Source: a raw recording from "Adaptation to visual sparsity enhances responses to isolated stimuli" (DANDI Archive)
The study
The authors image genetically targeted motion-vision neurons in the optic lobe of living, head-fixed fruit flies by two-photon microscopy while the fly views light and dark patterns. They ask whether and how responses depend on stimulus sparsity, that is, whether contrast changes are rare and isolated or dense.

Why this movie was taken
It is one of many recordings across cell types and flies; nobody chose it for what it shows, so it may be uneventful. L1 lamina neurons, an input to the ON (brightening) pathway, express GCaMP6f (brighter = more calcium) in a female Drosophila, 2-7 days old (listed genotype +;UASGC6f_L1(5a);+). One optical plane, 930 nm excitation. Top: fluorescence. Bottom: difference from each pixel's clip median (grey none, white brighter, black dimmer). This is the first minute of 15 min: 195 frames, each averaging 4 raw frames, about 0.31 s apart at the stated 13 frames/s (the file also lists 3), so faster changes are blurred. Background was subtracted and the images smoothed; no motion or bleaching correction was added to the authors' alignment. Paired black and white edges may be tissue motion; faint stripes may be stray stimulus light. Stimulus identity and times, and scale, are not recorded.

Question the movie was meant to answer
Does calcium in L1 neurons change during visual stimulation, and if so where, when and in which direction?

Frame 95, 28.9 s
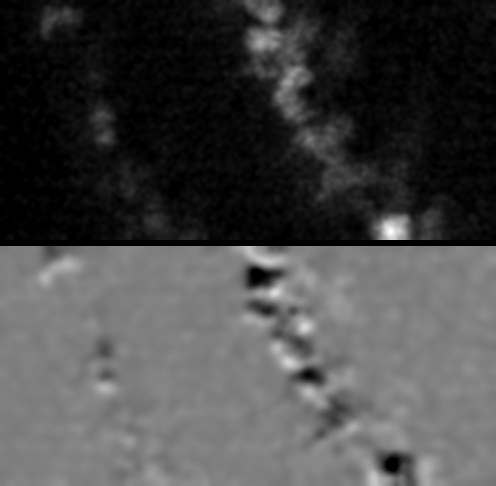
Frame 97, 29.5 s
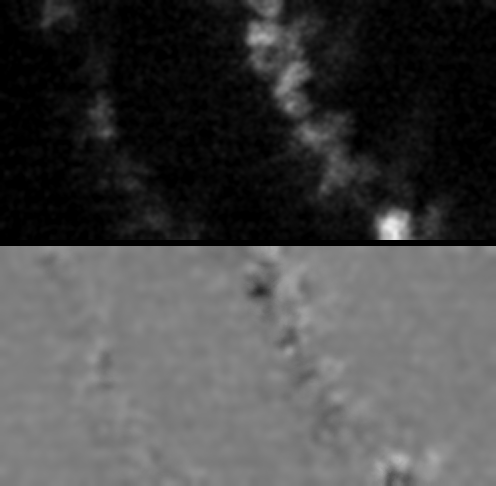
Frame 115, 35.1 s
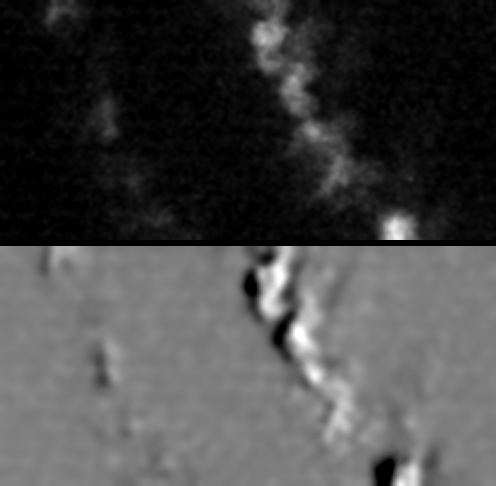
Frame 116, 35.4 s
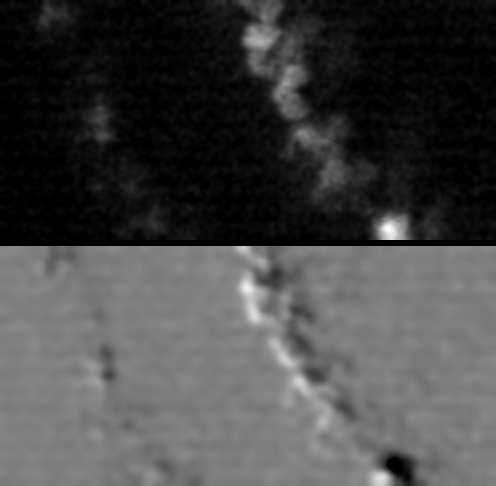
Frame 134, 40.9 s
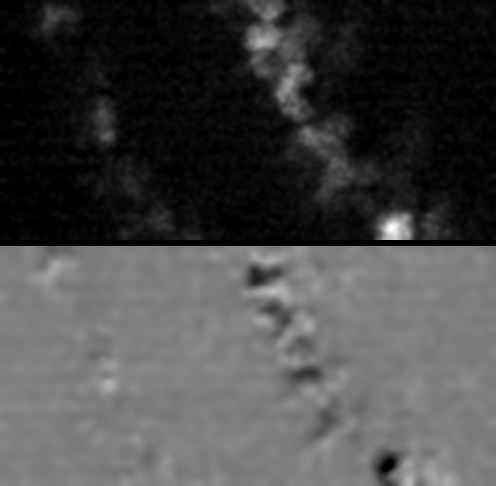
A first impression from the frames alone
Brief calcium transients run along the row in both directions. Seen: the middle leads at 27.1-27.4 and 55.7-56.0 s, and the opposite end leads at 39.7-40.0 and 48.0-48.3 s. Each passes within about two time points, and the last occurs with almost no tissue movement. Background noise does not step, so overall screen light probably does not change. Inference: neighbouring columns are depolarized in turn by a dark feature crossing the field, with two opposite directions of travel. Spontaneous or laterally spreading activity is not excluded.

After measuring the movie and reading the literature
Moving stimulus sweeps along L1 nerve endings
Four times in one minute, neighbouring fly visual nerve endings lit up one after another along a row, apparently twice in each direction (three clear, the first weaker), and two other flies recorded over the same minute showed matching sweeps, so these are most likely ordinary map-like responses to something moving on the screen.

The cause cannot be tested directly: no stimulus log, screen-off control or receptive-field map is available. What follows separates what is seen from what is inferred.

L1 neurons carry the light signal into the medulla, one cell per column, and neighbouring columns view neighbouring points. A bar crossing the screen should light terminals in sequence, reversing when the bar reverses.

Seen: the dim left row has four brief transients after 23 s, typically 50 to 75% and about 30% in the middle terminals at the first. At 27.1 and 55.7 s the middle leads; at 39.7 and 48.0 s the other end leads; the terminal between generally takes an intermediate share. Three of four are clear. The first is weaker: in a fixed window its rank order fails (-0.22 against -0.87, -0.87, 0.87), because one middle terminal rises again at 28 s. Motion does not explain it: whole terminals brighten, corrected and raw traces agree, and the bright row does not follow. The reader's claim of little movement is wrong for 48 s but holds at 55.7 s, and the steady-background claim is also doubtful. Averaging or scanning cannot produce an order that reverses.

Two other flies were recorded over the same first minute, and both match. With fixed windows, 11 of 12 event signs agree across the three flies, 9 of 12 strongly. Because random windows reach |rho| of 0.8 in 7 to 21% of cases, single windows prove little. The stronger test is a direction index over the whole 23 to 60 s: the two L1 flies correlate at 0.54 at zero lag, against at most 0.16 at unrelated shifts; Mi1 reaches 0.59, but three frames away from zero lag. Two recordings from other times do not match at zero lag (701 and 756), though 701 reaches 0.44 at an unrelated shift.

Inferred: a scripted opening stimulus, flicker then features crossing in opposite directions. The first 18 s share a flicker of about 2.07 s in all three flies, with L1 and Mi1 roughly in antiphase. That fits L1's known rise to darkening (PMC8967382), so a dark feature or a light bar's trailing edge is likely but not shown; the source abstract says sparse light also evokes positive responses.

The source paper was unavailable, so Methods and figures were unchecked. Retinotopic tiling by L1 to L3 is in print (PMC5584994), and L1 responses to moving edges are published. The finding is real and probably stimulus-driven, but expected. One loose end remains: in both L1 flies only one of two rows responds appreciably.

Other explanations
1. Spontaneous or laterally spreading waves. For: no stimulus log or screen-off control. Against: shared clock times and mostly shared direction signs in 3 flies. Likelihood 0.04.
2. Tissue motion or focus change. For: edge pairs in the main row and about 1.5 px displacement at 48 s. Against: signal fills whole terminals, alternates between ends, survives correction, occurs with little motion at 55.7 s; right row does not follow. Likelihood 0.01.
3. Stray screen light or scan effects. For: background rise at the right. Against: increases are confined to terminals, the neighbouring bright row changes little, and a raster always runs one way within a raw frame (about 77 ms at 13 frames/s) so cannot reverse order by 0.3 s. Likelihood 0.02.
4. Light rather than dark feature. For: source abstract. Against: OFF-like flicker phase. Open, about 0.25 to 0.3; this concerns polarity, within the best explanation.

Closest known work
Nearest: PMC8967382 (opened): L1 axon terminals in layer M1 with GCaMP6f respond to moving ON edges and luminance steps, falling to increments and rising transiently to decrements. Same: cell, indicator, moving stimulus, polarity. Differs: ROI traces are trial-averaged; the passages read show no sweep along a row. What is left as new is only the display of the expected sequence in single events.
PMC5584994 (opened): states that L1 to L3 retinotopically tile the visual field and images L2 terminals during flashes. Same: the retinotopy that predicts the sweep. Differs: L2, no moving feature in the passages read.
PMC13211874 (opened): Mi1 responses to light flashes, and C2/C3 responses to edges in eight directions. Same: columnar visual responses, Mi1 ON polarity. Differs: no L1 lag sequence in the passages read.
PMC8371135 (opened): bar-mapped receptive fields of Tm9 and Tm4. Same: position-dependent responses in columnar cells. Differs: cell types.

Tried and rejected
Against or neutral to my reading:
- Fixed-window rank test: main event 1 gives -0.22, 818 event 3 -0.24, Mi1 event 1 0.25; random windows reach |rho| >= 0.8 in 12.5%, 7.1% and 21.4% of cases in main, 818 and Mi1 792. The higher values in a check used windows chosen after viewing.
- Mi1 direction index: the first version did not flag event 2; the second correlates with main at only 0.07 at zero lag, peaking at 0.59 at +3 frames.
- The control 701 reaches r 0.44 at an unrelated shift, and single windows there reach 0.87 and -0.71, so order in one window proves little.
- 756 gives -0.87 in the last window, at an unrelated recording time.
- Right-side background rises at the events.
- The pre-dip test for light against dark bar was inconclusive; a small bump about 0.9 s later in both L1 flies (0.14, 0.13) is unexplained.
- Segment-wide cross-correlation of M and B is symmetric, since both directions mix.
- No speed in degrees per second: scale and screen geometry are unrecorded.
- The first registration script failed and was rerun.

Could processing produce it? Averaging 4 raw frames limits lags to about 0.3 s but acts equally on all terminals and cannot create an order that reverses; detrending is likewise per terminal. The one-minute excerpt only limits the count to four events.

